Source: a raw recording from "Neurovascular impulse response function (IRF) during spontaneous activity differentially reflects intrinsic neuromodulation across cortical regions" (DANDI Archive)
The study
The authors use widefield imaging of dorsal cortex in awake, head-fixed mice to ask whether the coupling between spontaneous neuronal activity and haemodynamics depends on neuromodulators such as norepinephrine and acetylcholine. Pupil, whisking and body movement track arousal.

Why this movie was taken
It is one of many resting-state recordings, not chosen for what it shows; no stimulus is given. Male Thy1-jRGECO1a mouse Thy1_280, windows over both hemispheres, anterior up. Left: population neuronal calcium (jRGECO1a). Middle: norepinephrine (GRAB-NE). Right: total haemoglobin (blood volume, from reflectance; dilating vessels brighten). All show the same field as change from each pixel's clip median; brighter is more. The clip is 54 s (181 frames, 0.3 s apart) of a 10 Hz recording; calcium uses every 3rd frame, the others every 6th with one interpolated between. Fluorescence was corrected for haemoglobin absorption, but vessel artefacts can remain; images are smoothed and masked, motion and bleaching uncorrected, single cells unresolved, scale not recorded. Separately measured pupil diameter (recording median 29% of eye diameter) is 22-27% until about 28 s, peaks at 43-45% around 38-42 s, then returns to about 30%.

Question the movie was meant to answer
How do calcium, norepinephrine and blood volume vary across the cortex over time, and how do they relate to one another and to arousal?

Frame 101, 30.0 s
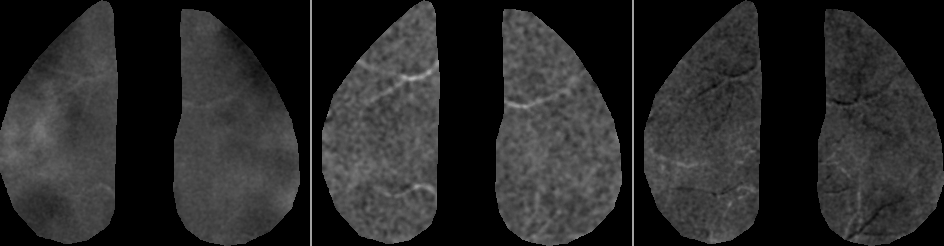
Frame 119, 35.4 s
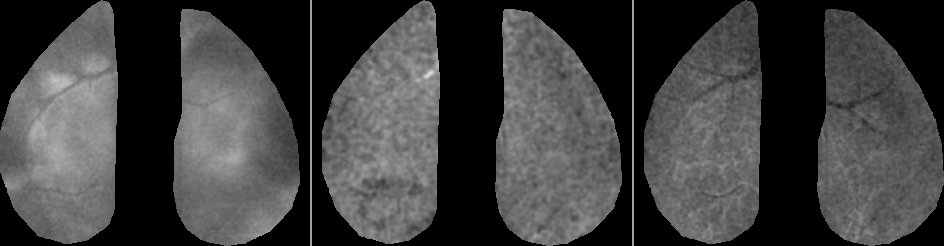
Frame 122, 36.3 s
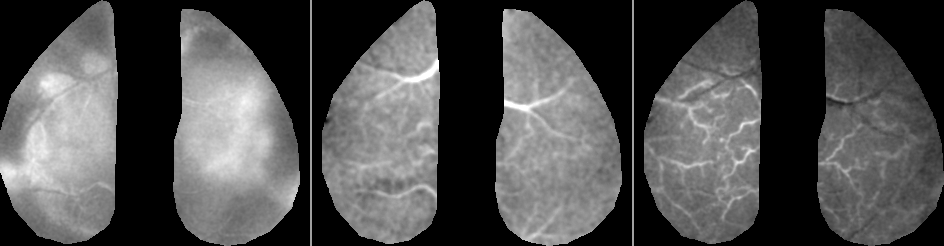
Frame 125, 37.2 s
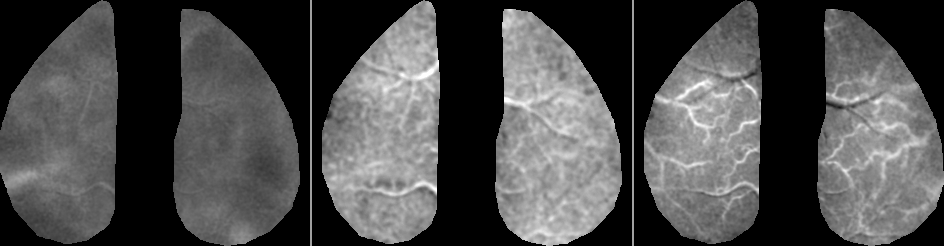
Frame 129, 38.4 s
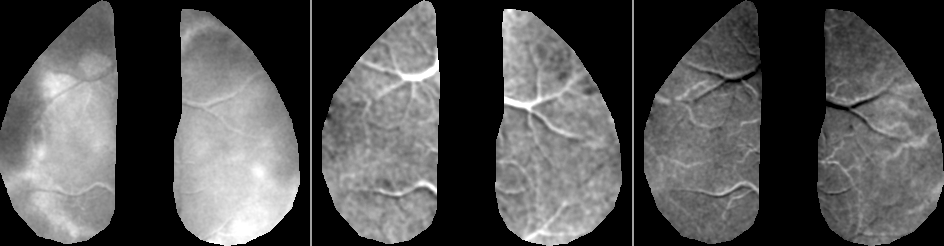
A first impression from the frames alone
A lateral site that is locally active before the arousal surge becomes a recurring local calcium pit for about 11 s after it. Seen: this site is a discrete focus at 30.0-33.9 s and part of a bright oval at 36.3-39.9 s. It is then a local low at 42.6, 44.7, 47.7, 53.4 and 54.0 s, with the wider lateral area low at 45.6-46.2, 49.2 and 52.2 s. Most earlier troughs (9.0, 16.8, 19.8 s) lay more centrally. The notes mention lateral lows but never link them to the site's earlier activity. Inference: use-dependent depression, local inhibition or withdrawn whisker input could silence a heavily used column for many seconds. Weakness: a small spot at its border lights at 52.2 s and the trough is frontolateral again at 50.7 s, so any refractoriness is incomplete. Local residual haemoglobin correction is also possible.

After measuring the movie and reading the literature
Small cortical patch goes quiet after arousal surge
After one of nine measured activity surges in four mice, a small patch of left lateral cortex stayed dimmer in calcium than its surroundings for at least 12 seconds; other equally active patches did not, so exhaustion from heavy use is not supported, and the cause is unknown.

One of nine measured surges left a local calcium hole, so nothing general can be claimed. An awake, unstimulated mouse shows a large arousal surge at about 35-41 s. The first reader saw that a spot in left lateral cortex, bright before and during it, looked like a hole afterwards.

The hole is seen. Relative to its surround the spot averages +0.18% before, +1.07% during and -0.74% after the surge. Chosen on one half of the late period, it is still in the lowest 0.4% of the field in the other half. It is the only patch more than 0.5% below its earlier level, and has not recovered when the clip ends. But the earlier foci lie more anteriorly, and a pixel chosen from the 33.9 s focus falls only -0.29. Nor is the hole unique: the same choose-and-test procedure before the surge finds lows elsewhere down to -0.65, and two other mice show -0.70 and -0.82.

Could processing have made it? Subtracting each pixel's clip median cannot create a change within the clip, and calcium frames are not interpolated. The excerpt sets the 11 s and supplies only one large surge. Haemoglobin correction is unlikely: blood volume moves alike at spot and surround and predicts about -0.01% against -0.66%, though raw fluorescence was unavailable.

Fatigue after heavy use is not supported. Surge strength does not predict later level across the cortex (rho 0.05), and 87.6% of the 647 most active sampled pixels end above baseline. The brighter left frontal patch ends raised. Eight other surges left no comparable hole. A weak negative relation appears after several surges but mostly reflects broad medial-lateral patterns. Fatigue confined to this column remains possible. Average whisking is unchanged.

An arousal-linked lowering of somatosensory cortex is attractive because voltage imaging shows barrel cortex hyperpolarising with arousal (PMC5883328), and here the spot follows pupil by about 6 s (r -0.77). That relation rests on this surge: it is absent before 34 s and after 42 s in the same clip, and in all seven matching places in four other movies. In the same mouse's other recording the spot is low while arousal rises, not after a surge.

I therefore commit to an ordinary slow local fluctuation as most likely (45%), with an arousal-linked change next (30%). Locking to surge offset in this clip is the main evidence against me. Cause and mechanism are untested. The record's abstract does not mention the pit; the paper was not found. Averaging every surge in the full recordings, with an atlas and raw fluorescence, would decide it.

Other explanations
1. Arousal-linked, area-specific lowering of somatosensory cortex, about 30%. For: in this clip residual site calcium falls 6 s after pupil (r -0.77; -0.78 with global calcium partialled); frontal and medial cortex is up while lateral is down; PMC5883328 reports barrel-cortex hyperpolarisation with arousal. Against: 0 of 7 homologous lateral ROIs in four other movies reproduce it (r -0.24 to +0.36 at 6 s, all or quiet bins); before 34 s in this same clip r is -0.14 and after 42 s +0.18, so it rests on the one surge. The right-hand ROI here is -0.41. The site first rose strongly, and the patch is small and asymmetric.
2. Use-dependent depression, afterhyperpolarisation or local inhibition, about 15%. For: onset at surge offset; pit pixel at the 82nd percentile of surge calcium. Against: change vs surge calcium rho 0.05 (both hemispheres), -0.02 (left); 36 or so of 647 sampled highly active pixels (5.6%) fall below -0.5 and 87.6% end above baseline; the left frontal patch with +8.0% surge ends at +0.62; local peaks before the surge are followed by about 1 s of lowering; 0 of 8 other surges left a pit. Some tests on other surges did give negative correlations (Thy1_332 -0.57, Thy1_288 -0.50, Thy1_302 -0.83, and -0.23 for this surge on quiet frames), but they shrink to -0.10 to -0.31 after spatial high-pass, so they are mostly broad medial-lateral patterns. Selective fatigue of this one column is not excluded.
3. Haemoglobin correction or vessel artefact, about 6%. Against: HbT rises alike at site and ring (+0.79 vs +0.91 post) and is near baseline late (-0.02 vs +0.04) while the pit persists; high-pass slope 0.13%/uM predicts about -0.01% against -0.66%. For: raw fluorescence and the oxy/deoxy split were unavailable; over all times local calcium and HbT correlate 0.30.
4. Less whisker input, about 2%. Mean whisking 0.084 early, 0.085 late; 42-44 s is low (0.05), and which whiskers moved is unknown.

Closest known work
Nearest opened: PMC5883328. Widefield voltage imaging, awake mice; barrel cortex hyperpolarises with locomotion and pupil dilation over 0-10 s. Same: seconds-long, area-selective somatosensory lowering linked to arousal. Differs: voltage, area average, no initial activation, no sub-areal pit. Left as new: one small calcium pit after one surge.
PMC11002944 (opened): Thy1-GCaMP6s widefield; calcium depression after activation by microstimulation or visual stimulation, with oxygenation still raised. Differs: imposed stimulus, visual cortex, depression can lie away from the electrode.
PMC6565743 (passages read): barrel cortex calcium rises with running and whisking; some cells fall with run speed. No post-arousal low in passages read.
PMC11177117 (passages read): similar imaging system; no such pit in passages read.
PMC4224415 (abstract opening only): slow afterpotentials in visual cortex slices; a cellular candidate for rival 2.

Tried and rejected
- Field-wide prediction that more surge activity gives a deeper later low: rejected.
- Change vs the 30-34 s foci: rho -0.43, vanishing to -0.04 after spatial high-pass, so a broad lateral-medial pattern.
- My own earlier preferred reading, an arousal-linked state change at 55%: lowered to 30% after the pupil-lag test failed in 7 of 7 ROIs of other movies and within this clip outside the surge.
- A check HbT/NE values used wrong panel offsets; replaced by a check. A check calcium values stand.
- Consecutive-window scan including surges inflates shifts; replaced by checks.
- Changepoint with surge frames removed falls at the cut (34.2 s), so it does not time the onset.
- A check failed on a missing module.
- Could not be run: raw fluorescence, full 10 min recording, atlas, whisker mapping, direct motion tracking (only change maps are supplied).

